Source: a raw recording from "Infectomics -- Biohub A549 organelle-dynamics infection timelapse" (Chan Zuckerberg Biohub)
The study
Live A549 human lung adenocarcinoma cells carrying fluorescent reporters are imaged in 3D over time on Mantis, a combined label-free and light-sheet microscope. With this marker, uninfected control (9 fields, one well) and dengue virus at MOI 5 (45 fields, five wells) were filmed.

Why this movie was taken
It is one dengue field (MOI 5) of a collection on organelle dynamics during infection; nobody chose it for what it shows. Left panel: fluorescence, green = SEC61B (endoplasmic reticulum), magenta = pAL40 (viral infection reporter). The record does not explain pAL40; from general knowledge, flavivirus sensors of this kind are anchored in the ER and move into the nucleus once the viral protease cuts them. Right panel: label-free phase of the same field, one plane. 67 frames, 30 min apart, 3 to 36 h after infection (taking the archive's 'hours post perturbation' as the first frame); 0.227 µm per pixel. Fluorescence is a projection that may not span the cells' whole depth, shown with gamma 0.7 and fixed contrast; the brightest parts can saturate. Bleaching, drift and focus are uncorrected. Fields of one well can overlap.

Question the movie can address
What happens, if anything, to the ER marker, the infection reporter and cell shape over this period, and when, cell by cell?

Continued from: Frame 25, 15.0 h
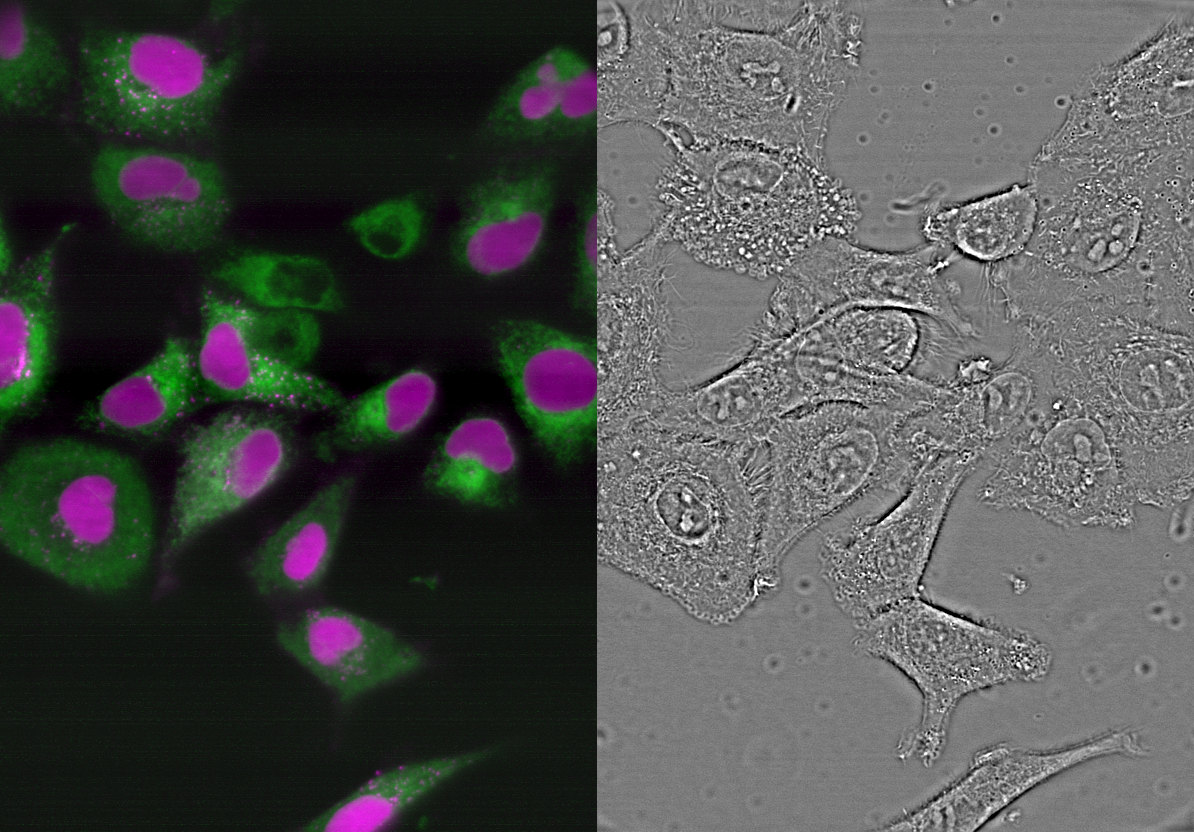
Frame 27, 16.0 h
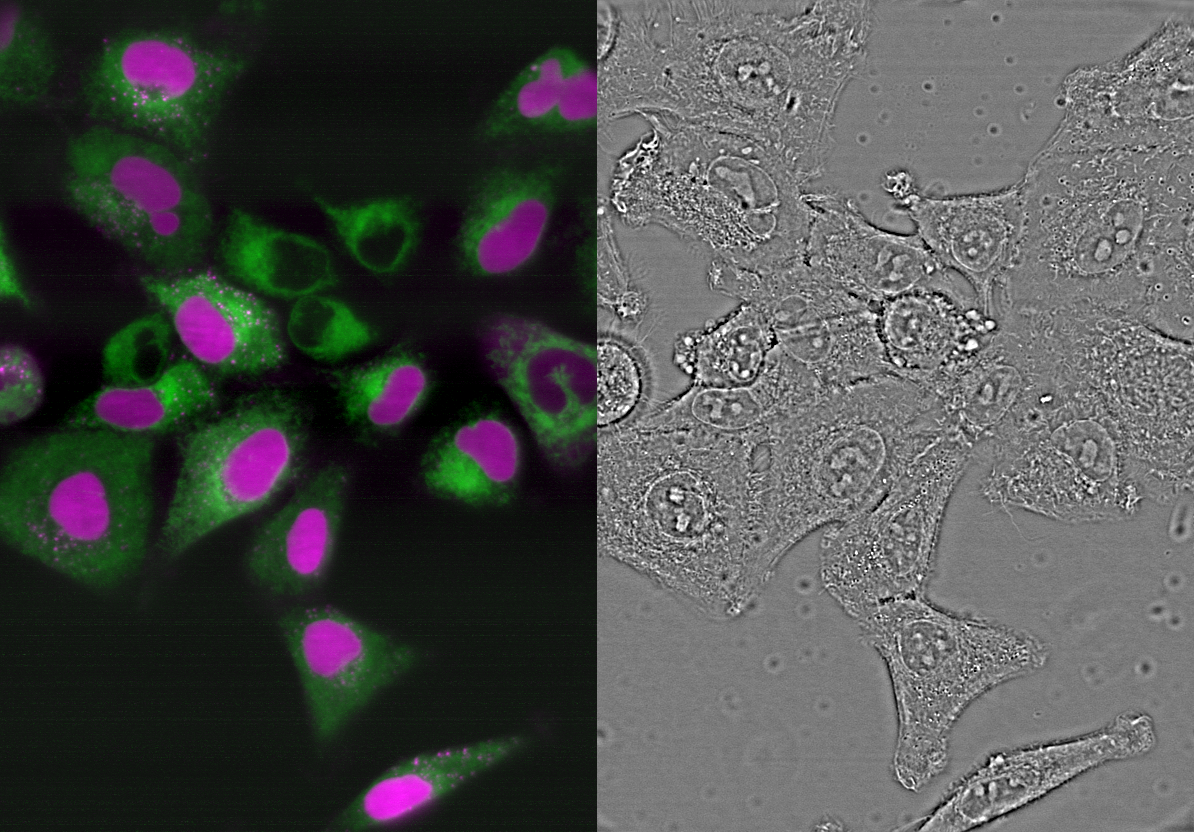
The large pAL40-poor cell has divided, so four pAL40-poor cells now stand where there were three. Its rounded body is gone by 15.5 h; two small, blebbing cells lie on either side of the punctate central cell, and a thin straight strand joins them across it. Both have SEC61B around a nuclear gap by 16.0 h. The strand is most likely the cytokinetic bridge of sisters that moved apart, tens of micrometres, before abscission. Neither can report infection.

The central pAL40-rich cell completes its sensor switch: nuclear pAL40 climbs further at both 15.5 and 16.0 h while the cytoplasm loses reporter and is left more purely SEC61B. Its ER and shape stay normal.

Two more cells with pAL40-filled nuclei probably enter mitosis. The left-edge cell is round by 15.5 h, with pAL40 dispersed around puncta, and stays round. The right-edge cell still has a full nucleus at 15.5 h; by 16.0 h that pool has emptied into the cytoplasm and SEC61B membrane intrudes into the old nuclear space, suggesting envelope breakdown before rounding.

Below the upper group, the round body now hangs from the nucleus by a narrow neck, supporting a lobe or bud.

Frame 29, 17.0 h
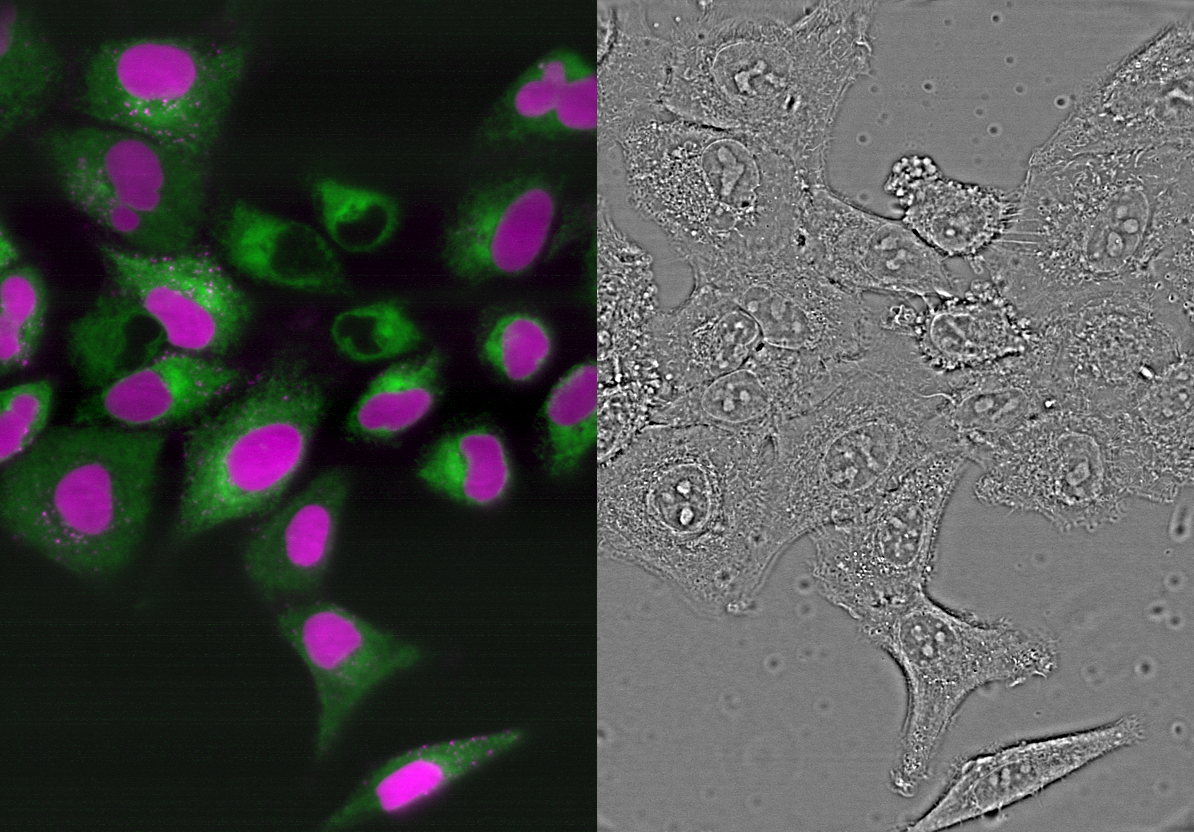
Two dividing cells finish mitosis and their daughters rapidly reload their nuclei with pAL40, confirming both mitoses suspected at 16.0 h. The left-edge cell has split by 16.5 h, with reporter concentrating in two irregular nuclei that fill further by 17.0 h; their lobes may reflect recent nuclear reassembly. The right-edge cell is rounded at 16.5 h, then two daughters with bright nuclei by 17.0 h. Such reloading shows persistent import-competent reporter, without proving protease is still cutting.

Among the pAL40-poor cells, the one beside the punctate cell flattens from its knobbly state, while the uppermost contracts onto retraction fibres as the bleb cluster at its edge grows. SEC61B still rims its nucleus, arguing against open mitosis; reversible contractility or early death remains possible. The thin strand between two pAL40-poor cells persists to 16.5 h and is no longer evident at 17.0 h, compatible with abscission but not proof of it.

The central pAL40-rich cell keeps its bright nucleus and reticular SEC61B, strengthening the switch.

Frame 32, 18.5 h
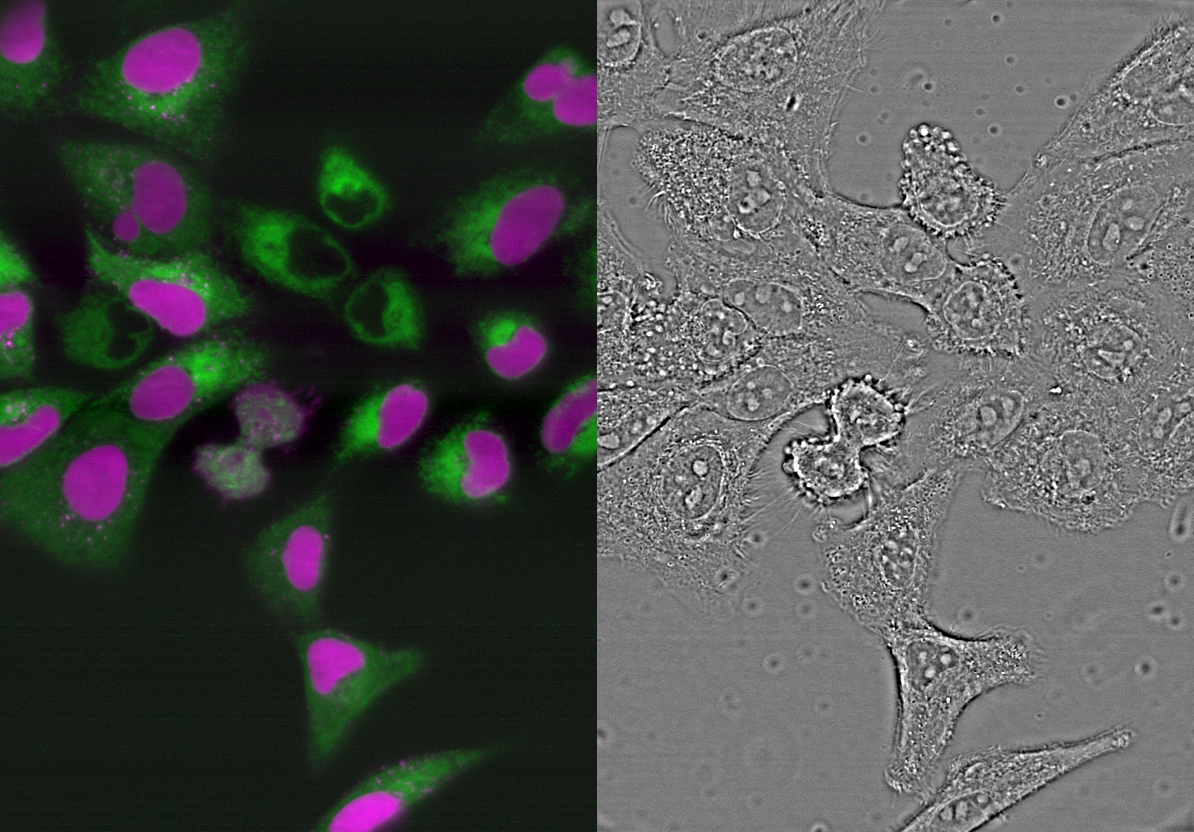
The central pAL40-rich cell divides some five hours after its sensor began to switch. Its nucleus is still full at 17.5 h. By 18.0 h the cell has contracted into a polygon on retraction fibres, its nuclear pool has spread through the cytoplasm, and SEC61B is excluded from a central chromosome region. By 18.5 h a narrow waist joins two blebbing daughters, with pAL40 still dispersed; the earlier divisions predict re-import next. If the sensor reports protease, infection has not blocked this cell's mitosis.

The left-edge daughters flatten and keep filled nuclei. The uppermost pAL40-poor cell respreads by 17.5 h, then contracts and blebs again by 18.5 h around an intact SEC61B nuclear rim, so its 17.0 h state was reversible contractility, not committed death.

In the right-hand pAL40-positive cells, SEC61B is concentrated on one side of the nucleus, which is indented in two of them. This could be early virus-driven ER gathering, but ordinary centrosome-side ER or incomplete spreading could look the same; some cells in uninfected fields also hold their ER to one side of the nucleus.

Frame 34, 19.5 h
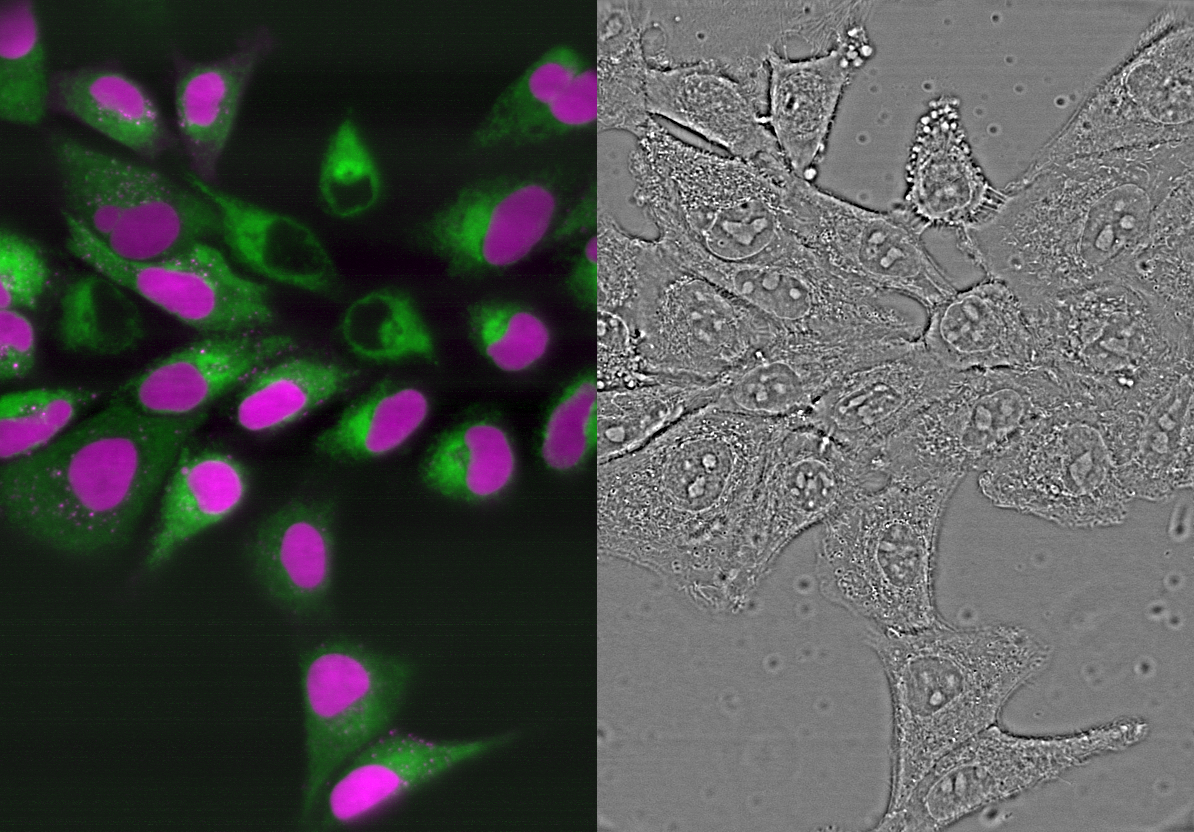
The pAL40-rich central cell completes division, and its daughters re-import the reporter as predicted. By 19.0 h both nuclei are bright and their cytoplasm is mostly SEC61B; by 19.5 h the cells have spread among their neighbours with nucleoli visible in phase.

The uppermost pAL40-positive cell of the upper group then repeats the sequence faster than the sampling resolves. Its nucleus is full at 18.5 h; at 19.0 h it has contracted onto retraction fibres with pAL40 dispersed and SEC61B excluded from a central region; by 19.5 h two daughters have reloaded nuclei, some cytoplasmic pAL40 and, in one, edge blebs. If the sensor reports protease, infected cells are still cycling.

SEC61B gathers beside the nucleus in the new central daughters and in several pAL40-poor cells too, so the one-sided ER noted at 18.5 h is weak evidence for viral remodelling. The uppermost pAL40-poor cell keeps blebbing and changing shape with its nuclear rim intact.

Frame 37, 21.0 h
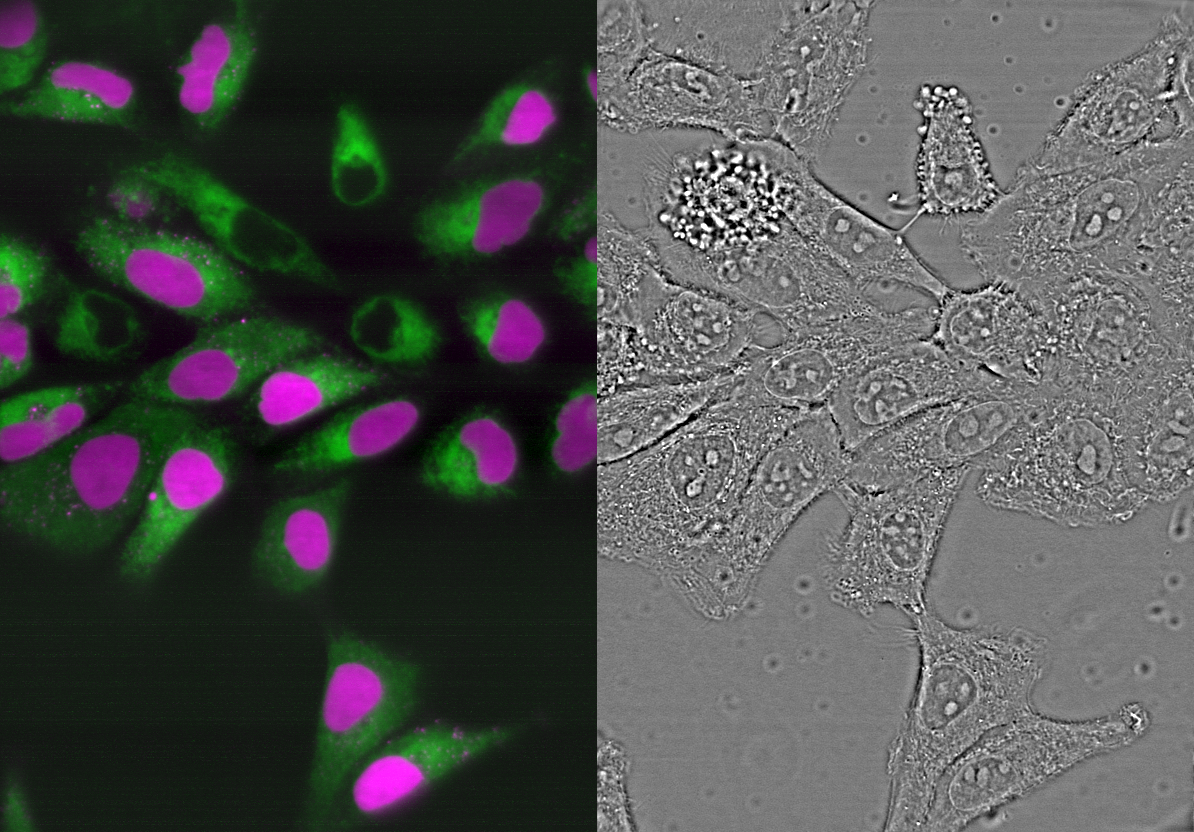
The lobed-nucleus cell below the upper group appears to die, the first likely death in this field. It is still spread with a full nucleus at 20.0 h. By 20.5 h it retracts and blebs, its nucleus shrunken and misshapen and some pAL40 in the cytoplasm. By 21.0 h it is a mass of blebs with only a faint pAL40 remnant and little SEC61B. A shrinking nucleus and collapse without daughters argue against mitosis. Apoptosis is likely, with reporter loss suggesting leakage or breakdown, though a rounded cell may partly leave the imaged depth. Dengue could have killed it, but its long-standing nuclear abnormality is an alternative cause.

The upper-right pAL40-filled cell divides: it is rounded with pAL40 dispersed at 20.0 h, and one daughter has a reloading nucleus at 20.5 h that is bright by 21.0 h; the sister is probably at the field edge.

The uppermost pAL40-poor cell still blebs around an intact SEC61B nuclear rim. Blebbing alone therefore does not predict death here.

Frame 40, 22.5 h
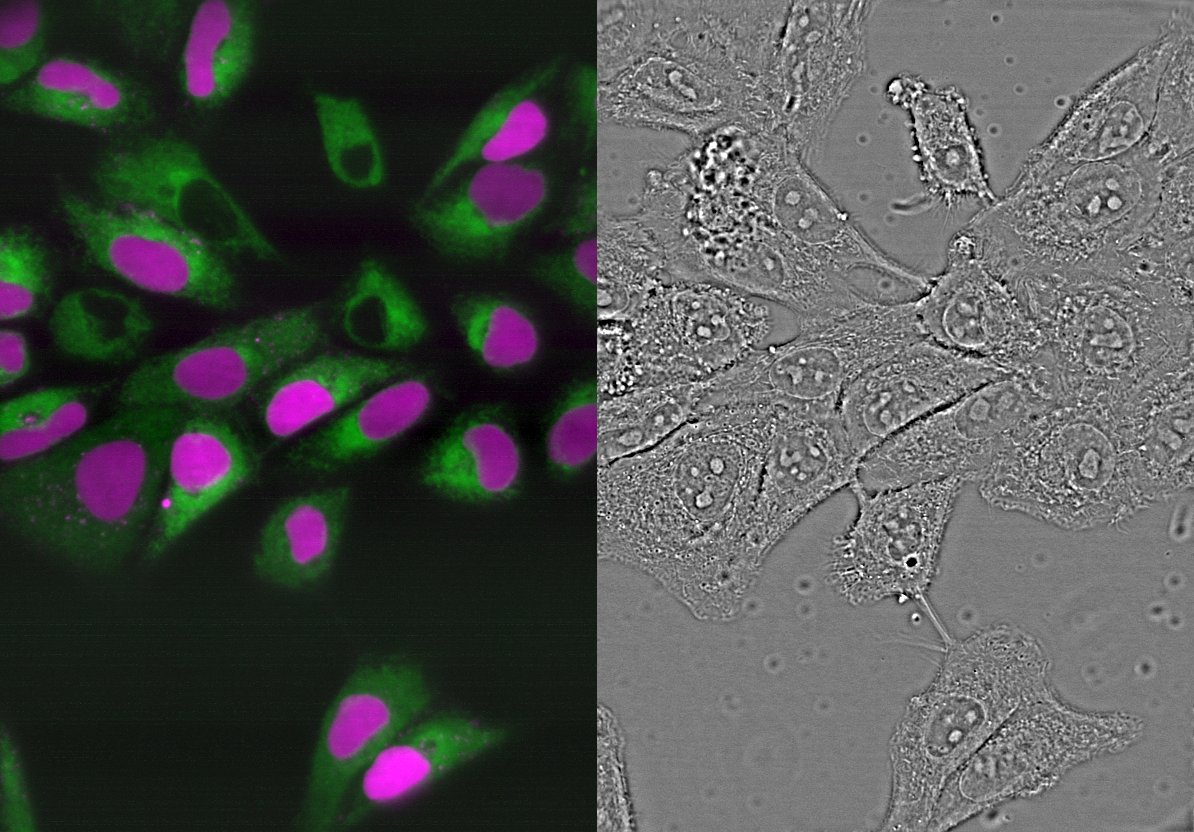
The death at 21.0 h now looks final. The lobed-nucleus cell loses its last visible pAL40 by 21.5 h, and what was a ball of blebs shrinks to coarse, dark granular debris that settles over its living neighbours. It neither respreads nor yields daughters, so rounding out of the imaged depth is no longer a good explanation. Whether dengue killed it remains open.

The survivors look stable: no division is evident, the pAL40-filled nuclei stay filled, and SEC61B stays reticular around them. The brief dimming at 21.5 h affects most cells and recovers, so it is not biological. At the left edge, a partly visible cell becomes coarsely granular in phase while its nucleus looks smaller and rounder, possibly a second cell in trouble.

Elsewhere cells keep moving. The cell at the cluster's lower tip pulls away from the bottom pair, leaving thin tethers. The uppermost pAL40-poor cell gathers its blebs toward one end around an intact nuclear rim, again without dying.

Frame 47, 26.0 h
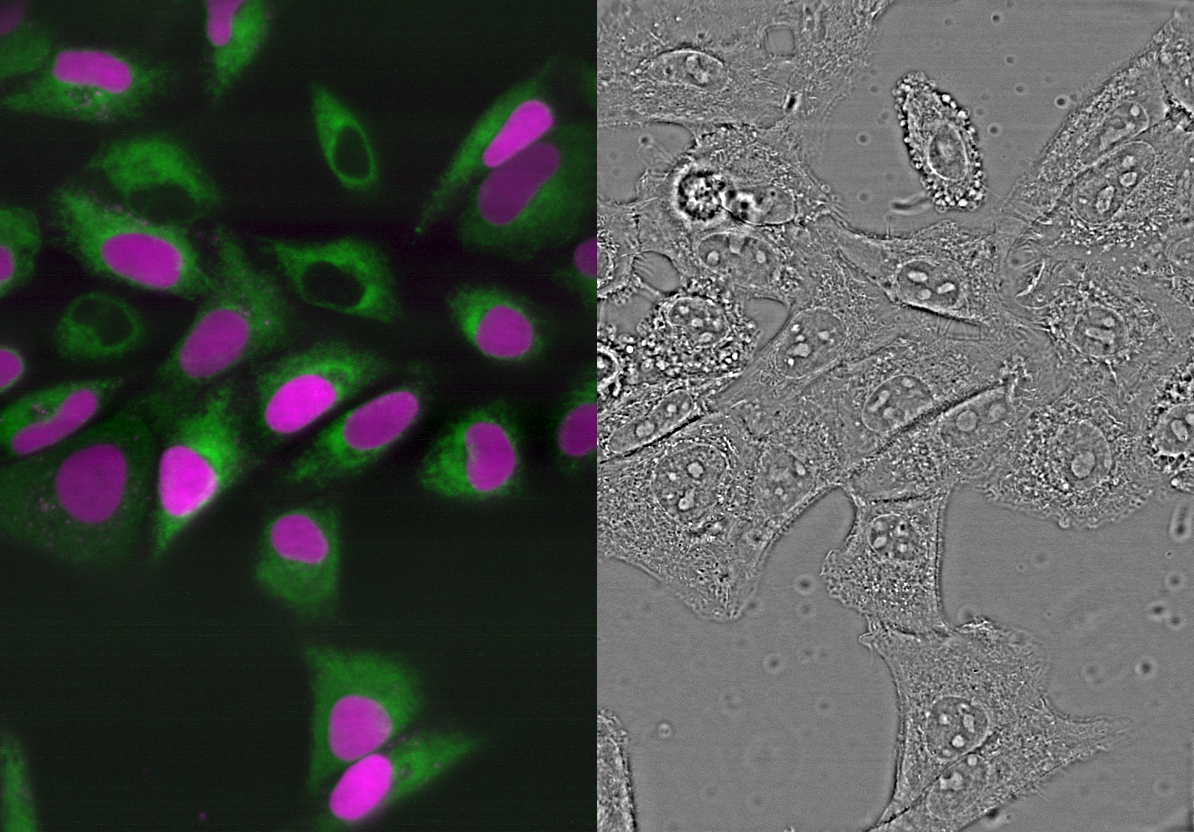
The cells in view survive this interval without a visible division, while perinuclear ER gathering grows in one of them. In the pAL40-bright cell at the lower edge of the main cluster, SEC61B intensifies against one face of the nucleus, most clearly from 25.5 h. This could reflect ER remodelling around viral replication sites, but polarity or local thickness could do the same; most neighbours keep broader, reticular ER.

The dead cell's debris compacts into a round mass by 25.0 h and lies on a pAL40-poor neighbour. Engulfment is possible, though its position alone cannot show it.

The lower-tip cell's break from the bottom pair was temporary: its tethers are lost, then it flattens and the two sides meet again by 25.0 h. The uppermost pAL40-poor cell smooths at 24.0 h, then becomes beaded again. The right-edge cell contracts and coarsens from 25.0 h with its nucleus still filled, so mitotic entry and stress both remain possible. The left-edge granular cell has not collapsed.

